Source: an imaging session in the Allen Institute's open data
# A motor cortex neuron that stopped hurrying

For nineteen minutes, one neuron in a mouse's motor cortex controlled a water spout. The brighter its calcium signal, the faster the spout slid toward the mouth. The mouse earned water on 88 of the first 95 trials, which looks like mastery. Yet the neuron's activity did not grow, and its timing became less useful. At first it tended to burst as each trial began, when a burst saved the most time. By the end it was most likely to burst when the spout had almost arrived.

Success was cheap, because the cell's baseline glow was usually enough to bring the spout in. That alone does not explain the change: the early bursts faded just when they had become more valuable. The session shows what a small cortical circuit did when it was rewarded often, whether or not it acted promptly. All the measurements come from this one session in one mouse.

## The circuit and the task

Layer 2/3 of motor cortex is a network of interconnected excitatory pyramidal cells and the inhibitory cells that restrain them. It combines sensory input with signals from other motor areas and passes the result to the deeper layers that command movement. Tying reward to one "conditioned" neuron asks whether this network can find that cell and drive it at the right moment.

Other work shows that it can. In a preprint on an earlier version of this task, conditioned neurons raised their activity 2.2-fold on average within 40 trials while most neighbours changed little. Local connections changed too, especially those of cells active before the trial began (Daie and colleagues, 2026, bioRxiv).

Here, 29 hand-picked cells were imaged 58 times a second, 150 micrometres deep in the primary motor cortex of a thirsty, head-fixed, eleven-month-old female. Excitatory neurons carried the calcium indicator GCaMP8s, tethered to ribosomes. Such tethering concentrates the signal in cell bodies and reduces the glow from surrounding fibres (Grødem and colleagues, 2023, Nature Communications). Activity is given as percentage brightening above a cell's baseline. A "burst" is a brightening of more than 40%; spikes were not recorded.

After 104 seconds of rest, the task began. Each trial opened with a tone, and the spout had ten seconds to travel 7 millimetres. Once it arrived, a lick released water. The spout then stayed for at least three seconds, and until the neuron's signal had been low for a fifth of a second. It withdrew, and the next tone followed three quarters of a second later.

The gain, meaning spout speed per unit of brightness, was cut three times: to 67% of its starting value near trial 13, to 39% at trial 27 and to 34% near trial 93. The mouse's training history is unknown, but she behaved as if she knew the spout, licking ahead of its arrival on 70 of 88 rewarded trials.

One signal needs setting aside. The strongest fluctuation shared by these cells looked like two opposed assemblies trading places every three seconds, with steps of up to 22%. It followed the clock of the microscope's motion tracker and was almost certainly the focus jumping. The activity measures below have it removed. It accounted for only 1% of the conditioned neuron's variance.

## 1. Bursts bought time, but most rewards did not need them

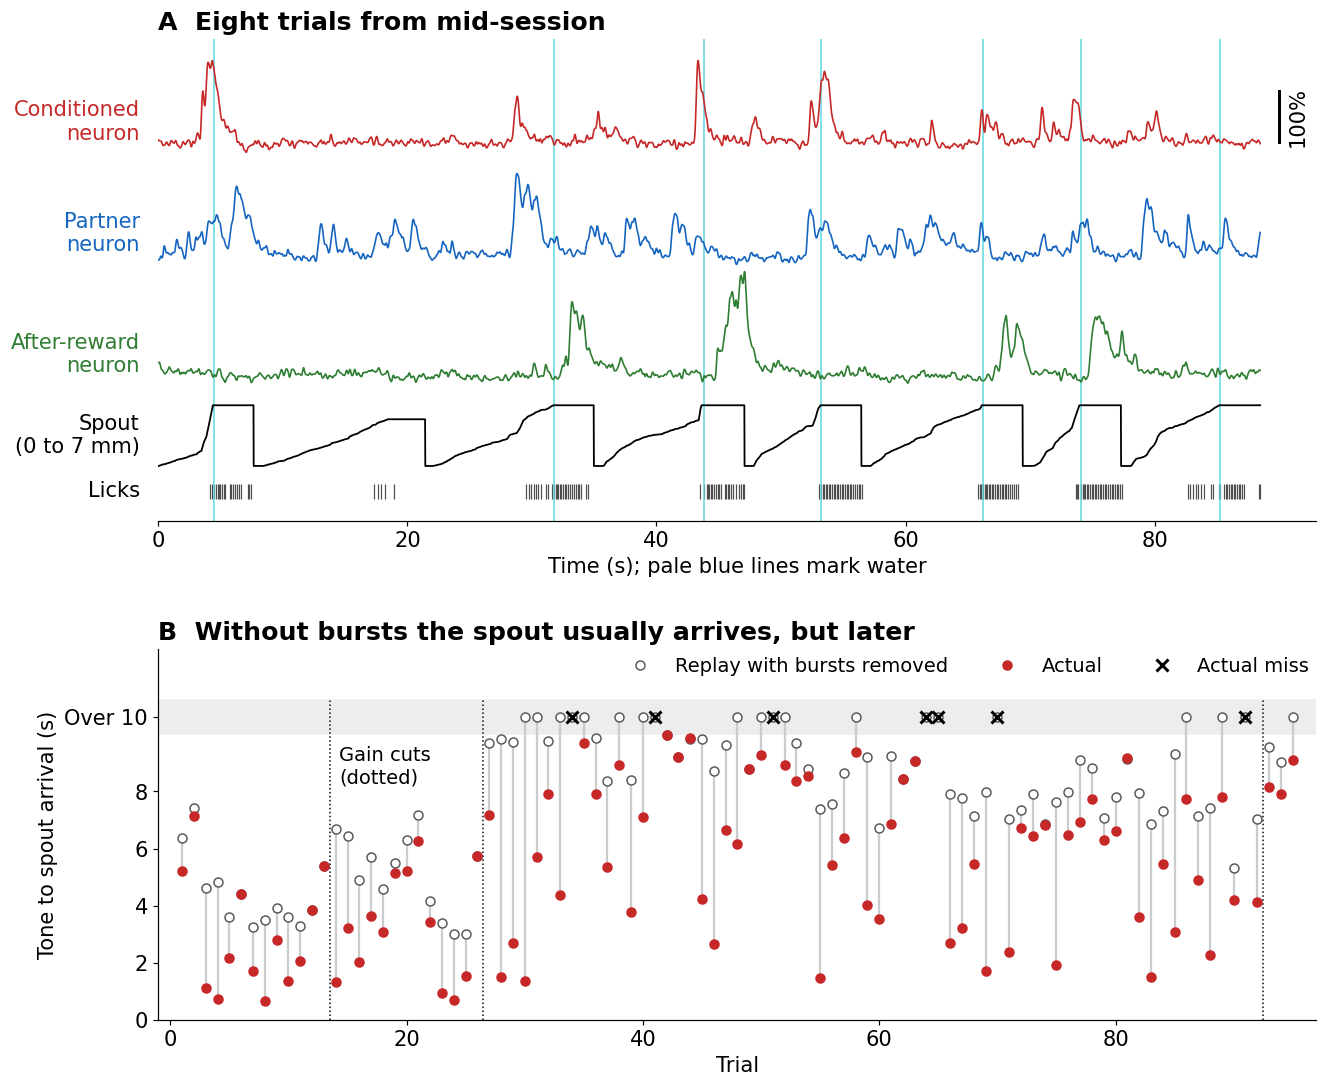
The conditioned neuron burst 127 times in about eighteen minutes. A typical burst doubled its brightness and lasted 1.4 seconds, and any burst during the approach made the spout lunge forward. Between bursts the spout kept creeping, because the cell's baseline sat about 19% above the level at which it began to drive the spout. This creep supplied roughly 63% of the travel on rewarded trials.

The contribution of the bursts can be measured by replaying the recorded signal through the spout's control rule. Intact, the signal reproduces all 88 successes and seven misses. With every burst cut out, it still succeeds on 75 trials: all of the first 26, and 49 of the 69 that followed the largest gain cut. The median wait lengthens from 5.4 to 8.0 seconds. This free ride depended on the baseline having risen since the rest period, when it sat only 9% above the driving level. At that brightness, nearly every burst-free trial after the cut would have failed.

Bursts also offered insurance. Of 78 real trials with a burst, 77 were rewarded, against 11 of the 17 without one, and all seven misses came after the largest cut. Still, a cell that never burst would have collected most of the water, two or three seconds later. Reward-driven plasticity is thought to depend on a difference in outcome between firing and not firing, and here that difference was more often a delay than a lost reward.

## 2. The neuron lost its early bursts and gained no overall activity

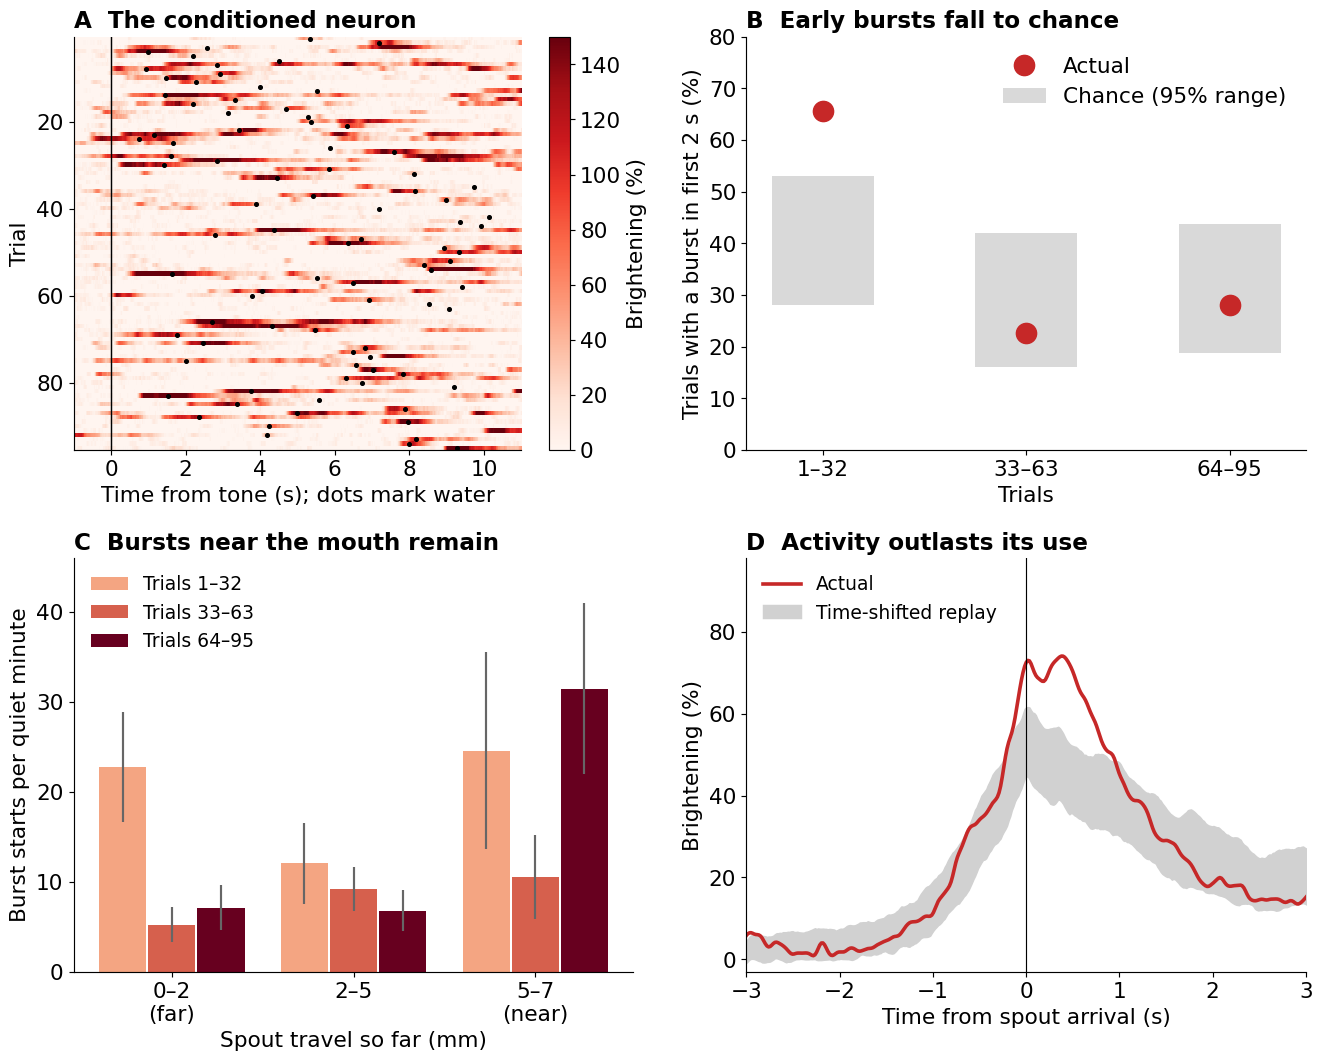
The conditioned neuron's mean brightening was 13% at rest, then 17%, 13% and 17% across the three thirds of the task. In the last second before water it averaged 48%, 48% and 53%, with no reliable trend. Bursts were more frequent in the task than in the brief rest period, at nine a minute early and six later, against four. Nothing resembled the growth that has been reported for conditioned neurons.

What changed was timing (panels A and B). In the first 32 trials, the cell was bursting within two seconds of the tone on 21. Shifting its activity in time relative to the trials gives about 13 by chance (p about 0.01). A few of these bursts began before the tone, so the spout's withdrawal may also have been a trigger. Prompt bursts appeared as early as the third trial, and they paid: the spout arrived in just over 3 seconds on average, against about 4 with shifted timing.

Over the remaining 63 trials, prompt bursts occurred on only 16, no more than chance. The cell's timing now gave no advantage. Arrival took about 7 seconds with either real or shifted timing in the middle third, and 5.8 against 5.4 in the last. The pause between trials also shortened, from nearly 8 seconds on average to under 5, because a lower gain made it easier for the cell to count as quiet. That is not the whole explanation. Among trials preceded by a short pause, prompt bursts still fell from 8 of 12 to 12 of 47.

Real trials did speed up by about 1.3 seconds between the middle and last thirds, which could pass for learning. The burst-free replay sped up by 1.0 second. The cell's baseline had drifted up by 6% over the task, and its neighbours' by a median of 9%, so a general brightening of the field can explain most of the improvement.

The prompt bursts dwindled a few trials after the largest gain cut, but not because they had stopped paying. With the spout creeping more slowly, a prompt burst saved a median of 3.2 seconds, against 1.9 before the cut. Why they faded is a guess. An input engaged at trial onset, perhaps tied to an effortful movement, may have lapsed because water usually came anyway. Habituation to the start of the trial, or falling arousal or thirst, could do the same, although licking after rewards did not decline.

## 3. The spout's approach, or the reach to meet it, seems to recruit the cell

The conditioned neuron's activity peaks sharply at reward, but much of that peak is built into the task: a burst brings the spout, so arrivals tend to fall within bursts. Time-shifted replays, in which the cell can know nothing about the spout, produce a peak of 52%. The real peak is about 70% (panel D).

The excess points to an influence in the other direction, from the task to the cell. When the cell was quiet and the spout had covered less than 4 millimetres, new bursts began at about 9 per minute. Within the final 2 millimetres, they began at 20 per minute. Nearness raised the rate 2.6-fold after allowing for time since the tone (p = 0.003), so the cell was not simply waiting out an interval. The contrast was sharpest in the last third, at 31 against 6 per minute, and weak in the middle third. In the first, bursts were about as likely at the start of the approach as at its end (panel C). Only 21 bursts began near the mouth, too few to show that this tendency was learned.

These late bursts achieved less than prompt ones, saving a median of 0.9 seconds. The cell also kept going once its job was done. From 0.2 to 0.8 seconds after arrival it averaged 67%, where shifted replays gave 45% (p < 0.001).

Water itself was a poor trigger. On the 21 rewards that found the cell quiet, a burst followed within a second only three times. Licking cannot be separated from nearness, since 15 of the 21 near bursts began after the tongue had first touched the spout. Allowing for it leaves an uncertain 1.9-fold effect of nearness (p = 0.09). Still, the cell often stayed quiet through whole bouts of licking, and it burst at rest, outside the task.

The cell probably receives input related to sensing the nearby spout or moving to meet it. If so, the apparatus closes a positive feedback loop: the spout's approach excites the neuron, and the neuron speeds the approach. A neuron can look like the author of an action while partly responding to it.

## 4. Its closest partner was there before the task

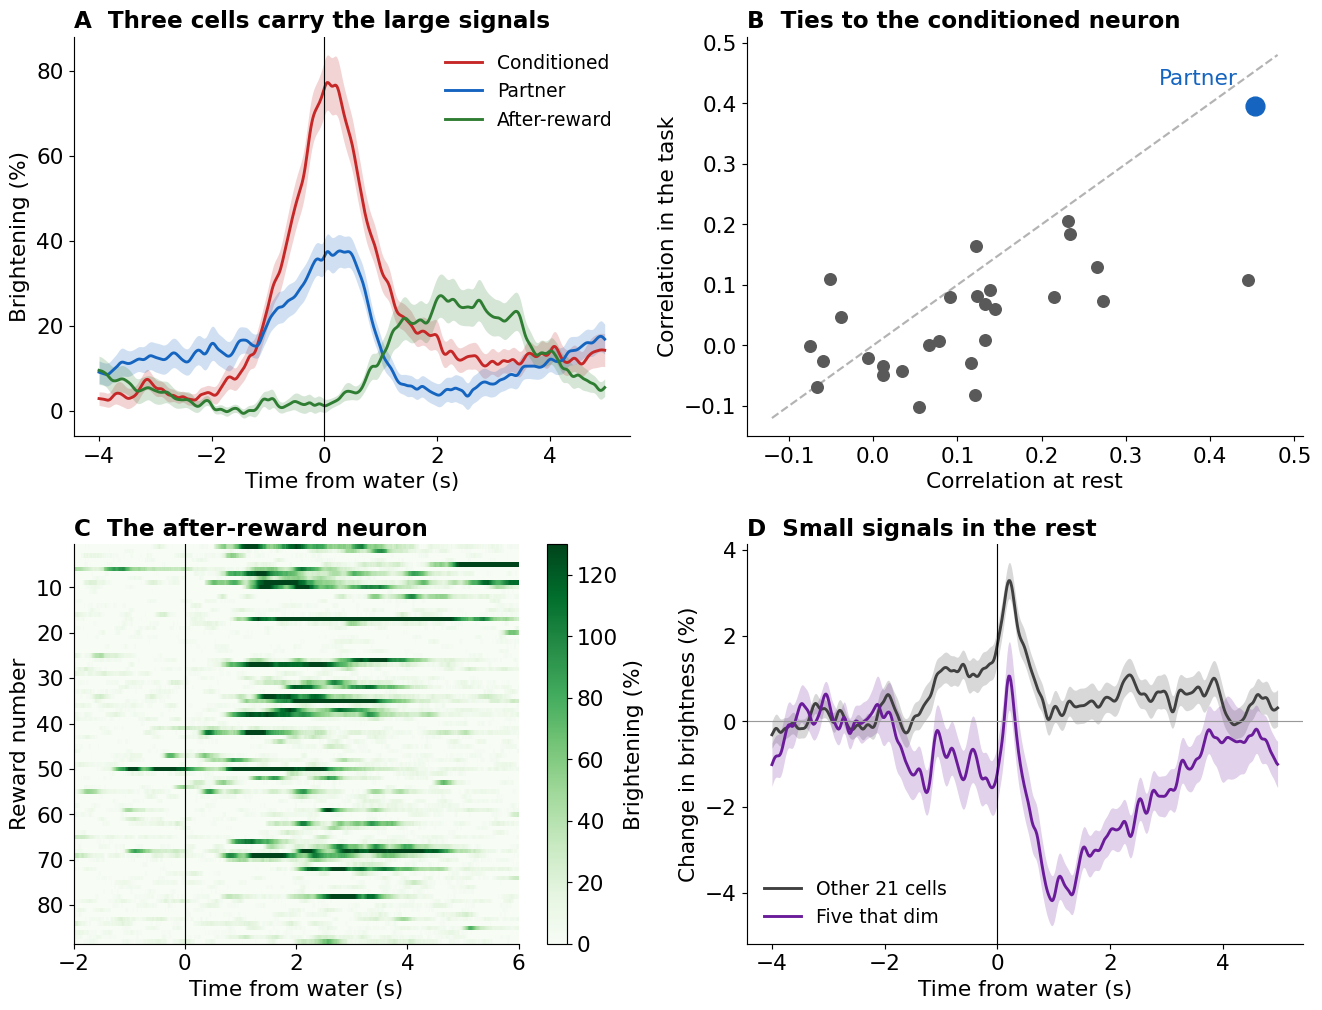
The activity around reward was concentrated in very few cells (panel A). Compared with two to four seconds earlier, the conditioned neuron rose by 64 percentage points and one other cell, its partner, by 23. About five more rose reliably, by no more than 5 points, once the glow shared across the field was discounted.

The partner's correlation with the conditioned neuron was 0.40, against 0.05 for a typical pair. On average neither led the other, although the starts of their shared bursts typically differed by about 0.2 seconds. They are separate cells: their frame-to-frame noise was independent, and about half the partner's bursts occurred without one in the conditioned neuron. Their shared rise around reward is only part of the link, because the correlation was still 0.24 away from rewards.

This session did not create the partnership. The correlation was already 0.45 at rest, and it stayed at 0.40, 0.35 and 0.44 across the thirds of the task. More broadly, a cell's coupling to the conditioned neuron at rest predicted its coupling during the task (r = 0.70 across 28 cells; panel B). There were exceptions, including one cell that fell from 0.44 to 0.11, though estimates from so short a rest are noisy.

The task thus drew on an existing group of co-active cells. Common input, recurrent excitation or both could bind them, and calcium signals cannot distinguish these. Any reward earned by the conditioned neuron tends to reach its partner while that cell is also active, which illustrates how hard it is for a circuit to credit one cell alone.

## 5. One cell answers a third of the rewards and ignores most others

The most unusual neighbour was active in the opposite phase of the trial. It was almost silent at rest and quiet as the spout came in. Only 17 of its 73 bursts began during the approach, which occupied half the time. Its activity rose about a second after water and peaked at 2.1 seconds, as the conditioned neuron and its partner subsided.

Its response was intermittent and varied widely in size (panel C). After 28 of 88 rewards it brightened by more than 20% over the period from 1 to 3.5 seconds, averaging 66% and reaching about 180%. After the other 60, the median was under 2%. The rewards were identical, and the mouse licked equally: 19.1 times in three seconds when the cell responded and 19.2 when it did not. A second cell gave rarer late responses, after six rewards.

Lick rate does not explain this cell, and a pure reward signal fits poorly too, because it responded strongly after one of the seven misses. A reasonable guess is that it accompanies an optional act at the end of a trial, such as shifting a paw or resettling the body. Its smooth average response hides a cell that usually does nothing.

## 6. Water brings a faint pulse, and some cells dim

The other 26 cells shared a small, fast response to water. On average they brightened by 1.8% over their level just before delivery, peaking 0.2 seconds after it (panel D). The pulse was just as large when the mouse had already been licking for a second, and on trials with no burst from the conditioned neuron. The tone produced no such pulse. It therefore seems tied to delivery itself: the water, or perhaps the sound of the valve. A signal so small and widespread could come from surrounding fibres as well as from cell bodies.

During drinking, one to three seconds after water, five of the 29 cells fell 2 to 4% below their level two to four seconds before it. Three had begun to dim before the water came. Cells that dimmed most in half the trials also dimmed in the other half. In the clearest case, the time spent in calcium transients fell from 6.6% to 2.9%. However, one of the five had almost no transients to lose and dimmed anyway, so blood flow or tissue movement may contribute.

In a different task, motor cortex pyramidal cells responded strongly to a novel reward and habituated with training, while two classes of inhibitory cell responded more reliably (Lee and colleagues, 2022, eLife). A faint excitatory pulse followed by suppression would fit that picture in an experienced mouse. Inhibitory cells were not recorded here, and a simple withdrawal of excitation would look the same.

## 7. When the loop broke, the neuron kept its partner

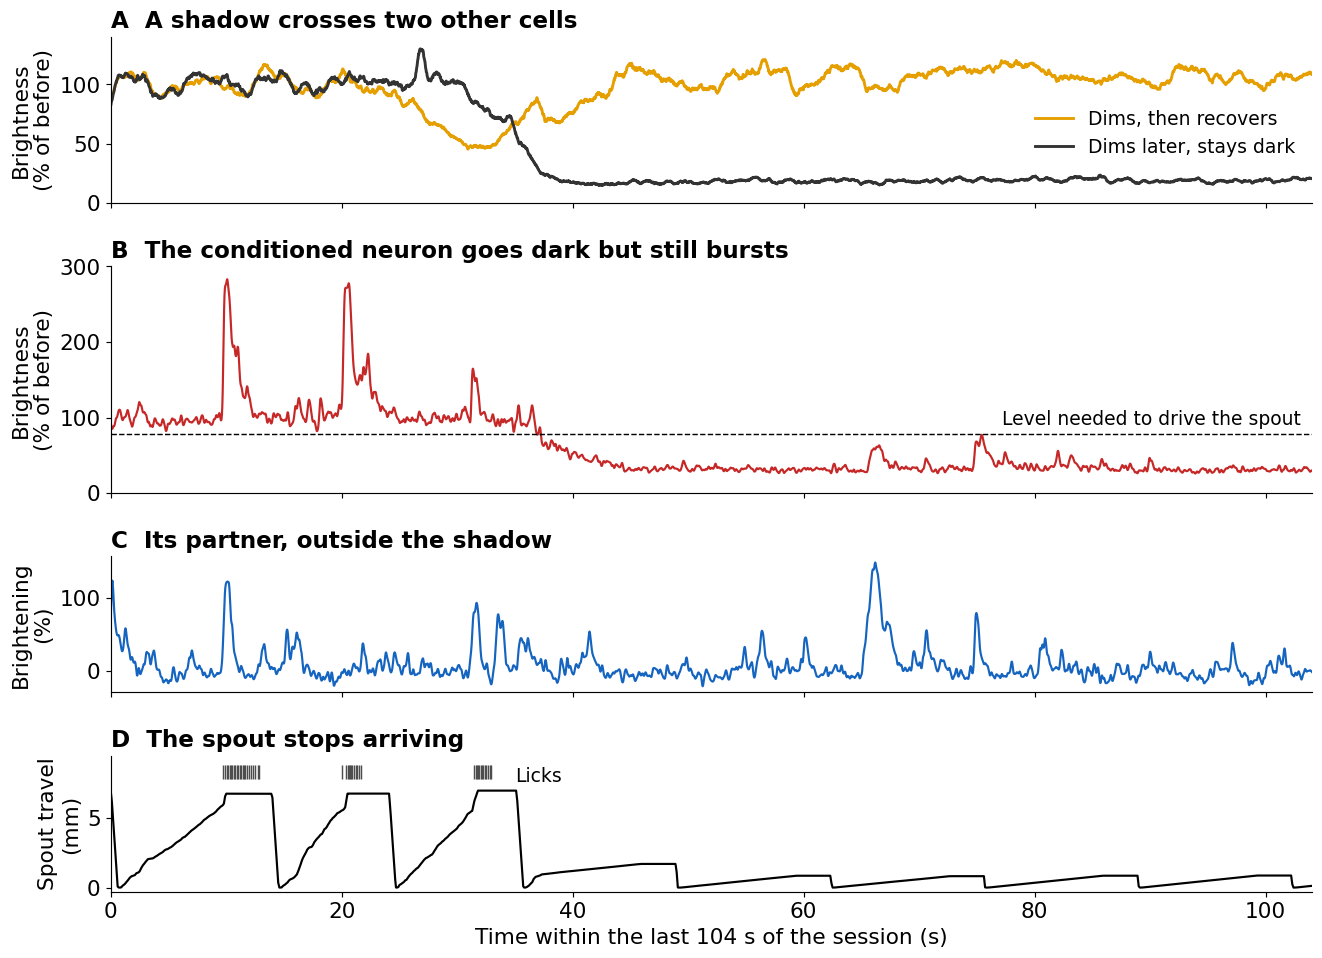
The session ended with an accident. Over about twenty seconds, a patch of darkness passed across seven cells. The first two largely recovered as later ones dimmed, and the other 22 kept their brightness. The conditioned neuron fell to a third of its baseline and stayed there. A spreading depolarisation would have begun with a wave of intense activity, and there was none. The likeliest cause is a bubble or debris drifting through the light path.

The cell was now too dim to drive the spout, which never travelled more than 1.7 millimetres, and the last five trials all failed. But the neuron was still working. It produced bursts of 97% and 141% above its new baseline, and its undimmed partner joined both. Those two events account for most of the pair's correlation of 0.53 in this period. As at rest, their joint activity needed no nearby spout, no contact with the tongue and no water.

The cell did not escalate when rewards stopped. Its mean brightening in that last minute was about 5%, compared with 16% earlier. Such lulls also occurred with the loop intact: in mid-session it went 66 seconds without a burst while the mouse collected four rewards.

## What this adds up to

In this mouse, a high success rate coexisted with a circuit that showed no sign of strengthening its control. The conditioned neuron kept its overall activity and its main partner. It lost the bursts that saved the most time, even as their value rose, and kept those that accompanied the spout's arrival. One session cannot say whether easy rewards, the gain cuts or simply the passage of time caused this.

The largest unknown is the body. The mouse sat in a tube, so there was no running to measure, and her face and pupil were not examined. Sideways brain motion, sampled once a second, was only a few micrometres and barely tracked the conditioned neuron, but its bursts could well accompany whisking or a forelimb movement. The easy-reward guess can be tested: if the spout stayed still whenever the cell was at baseline, prompt bursts should persist or grow.

